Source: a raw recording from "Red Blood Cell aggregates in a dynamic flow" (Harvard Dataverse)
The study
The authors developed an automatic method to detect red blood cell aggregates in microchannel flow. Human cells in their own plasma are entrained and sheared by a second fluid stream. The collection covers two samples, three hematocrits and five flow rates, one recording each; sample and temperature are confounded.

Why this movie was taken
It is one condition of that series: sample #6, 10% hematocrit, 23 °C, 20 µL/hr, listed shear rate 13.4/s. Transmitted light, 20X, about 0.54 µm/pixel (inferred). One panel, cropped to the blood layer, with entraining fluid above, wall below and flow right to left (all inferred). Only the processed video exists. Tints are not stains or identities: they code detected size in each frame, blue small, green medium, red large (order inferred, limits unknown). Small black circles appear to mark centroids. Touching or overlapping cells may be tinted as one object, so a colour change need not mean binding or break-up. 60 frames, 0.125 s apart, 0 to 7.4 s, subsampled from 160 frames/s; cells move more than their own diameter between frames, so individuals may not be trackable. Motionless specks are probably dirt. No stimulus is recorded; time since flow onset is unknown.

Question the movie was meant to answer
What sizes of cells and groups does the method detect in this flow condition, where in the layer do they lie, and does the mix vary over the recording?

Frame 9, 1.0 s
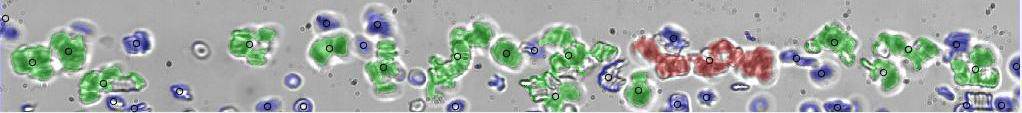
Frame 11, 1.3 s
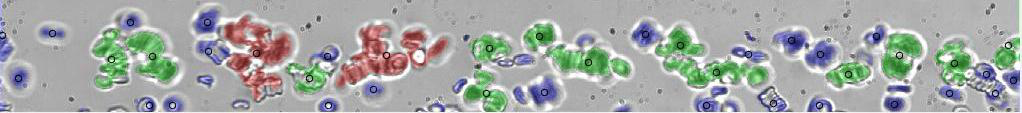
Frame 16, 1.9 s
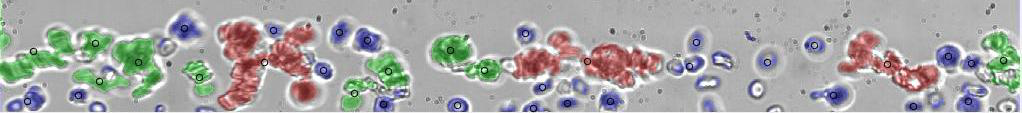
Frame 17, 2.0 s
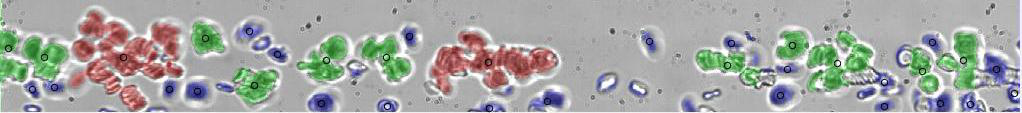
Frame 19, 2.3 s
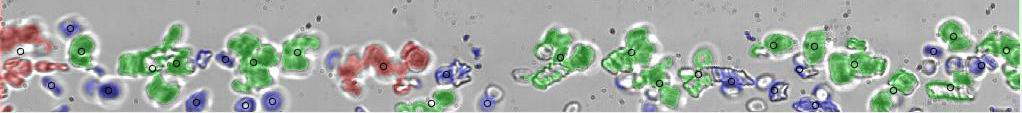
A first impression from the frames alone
The detector seems to miss fast, sharply focused rouleaux more than slow, haloed groups. Seen: sharp banded stacks and ring-like cells are repeatedly untinted, tinted only in part or split into small objects (1.3, 2.0, 2.6, 3.1, 6.3 s). Haloed, darker groups are usually filled completely. Sharp objects also move faster at similar heights (near the wall about 0.45 against 0.2 mm/s early; 0.37–0.4 against 0.24 mm/s late). Inference: missed detection is not random. It follows focus, and therefore probably depth, speed and local shear. The size mix would then be weighted toward slow planes, and comparisons between flow rates would change with focus height.

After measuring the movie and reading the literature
Cell detector under-marks low-halo, apparently in-focus red cells
In this film of flowing blood, 81 of 203 single-cell-to-small-stack objects with little halo (apparently in focus) were less than half marked by the automatic detector, against 8 of 788 haloed ones of the same size, and the low-halo class moves two to three times faster in the lower part of the layer.

Two tests limit this report. Focus was never varied, so focus as the cause is untested. And in this movie, the speeds of individually tracked objects do not predict how completely they are marked (182 tracks, partial rho 0.03), although that tracking loses nearly all the objects that matter.

What is seen is the detection gap. Some cells and groups are dark with a wide halo; others are rings, boxes or short stacks with thin outlines and bright interiors. With outlines made independently of the tint, 81 of 203 low-halo objects of 150-500 px are less than half marked, against 8 of 788 haloed ones. The mean gap is 0.41 (95% 0.37-0.45) and stays in both halves of the movie. It holds at every height band, in every third of the field and at three outline thresholds. Among objects of multi-cell size it is 19 of 73 against 2 of 784; banded rouleaux were not counted separately, and splitting is minor.

The speed claim holds for classes in the lower layer: 0.42 against 0.19 and 0.35 against 0.12 mm/s at the same height. The middle band overlaps and the top one rests on few cells.

In other movies the detection gap appears in 3 of 4; the slowest, 5H_Q5, has 0 of 16. The speed gap appears clearly only in 5H_Q35, in all four bands, where fast tracked objects are also less marked (0.58 against 0.95). 10H_Q35 shows no separation.

The best reading is that an intensity-based detector leaves near-focus cells unfilled because their interiors are close to background. Part of the gap runs through darkness (rho 0.55 falls to 0.30), but equally dark pixels are still marked less in low-halo objects. Raw edge steepness points the other way, so 'sharpness' must mean low halo or steepness for its contrast. Thin or face-on cells, rather than depth, remain a real rival.

Could processing of the video have produced this? The export is half-size, compressed, cropped and subsampled, and overlays all depths in one projection. Compression blurs colour, which could hide tint on thin outlines; it cannot explain wholly unmarked cells beside marked ones (32 of 203). Projection does mix planes, and is why depth is inferred. Subsampling hinders tracking, not completeness.

The group's open paper, PMC6053157, admits incomplete detection, blamed on lighting, and overlap between planes. The linked method paper was not available. What is left as new is the size of the loss by halo class and its link to faster cells in two of five movies; its effect on published sizes is untested.

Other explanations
1) Size filter. For: the smallest low-halo singles are often wholly untinted. Against: gap persists at 150-500 px and at 350 px or more (19 of 73 against 2 of 784). 0.1 as sole cause.
2) Uneven lighting, the group's own stated reason. For: local background correlates with tint (rho -0.22 to -0.28). Against: the gap has the same size in every third of the field (low-halo 0.51-0.58, haloed 0.93-0.97). 0.07.
3) Height in the layer. For: low-halo objects lie lower. Against: main movie gaps at all heights, 0.64/0.65/0.46 against 0.96/0.96/0.93. But in 5H_Q35 the top band shows no gap (0.97, n=25, against 0.99), and height does modulate it. 0.07.
4) Optical thickness, orientation or cell type rather than depth: thin or face-on cells give little halo and weak contrast. For: singles dominate, focus was never varied, effect shrinks when darkness is removed. Against: large class speed differences at the same height. 0.25, the strongest rival.
5) Tint removal or outlining error. Against: two decodings, three thresholds, visible untinted cells in the raw frames. 0.05.

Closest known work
Nearest opened: PMC6053157 (passages), same group and method. Same: incomplete detection and overlap of planes are admitted. Differs: cause given as lighting; no dependence on halo or speed and no measured loss in the passages read. What is left as new is the measured loss by halo class and its association, in two of five movies, with a faster class of cells. PMC8002955 (opened, passages): review of segmentation for microchannel blood flow, says thresholding works when object and background intensities are distinct; passages read give no focus-dependent loss. PMC3922779 (not opened, search summary only): segmentation of defocused bright-field images; a lead, not a test.

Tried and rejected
Minimum-channel tint removal made tinted pixels too dark and was replaced; conclusion unchanged. Tests of the tint removal on static or toggling pixels were uninformative. Template tracking is too sparse for low-halo cells: in the main movie speed did not follow halo (192 tracks, partial rho 0.05) or completeness (0.03); in 10H_Q10 and 5H_Q5 a weak opposite trend with halo appeared (0.09 and 0.08). Only 5H_Q35 tracks agree (-0.46). Raw edge steepness as a focus score goes the other way in all five movies (+0.09 to +0.39); scaled by contrast it agrees (-0.27 to -0.61). Whole-sample halo correlation is near zero in the slow movies (0.09 and 0.06) and, after core darkness is removed, 0.06 and 0.04. A single global pixel threshold was not sufficient. Heavy splitting was not supported.

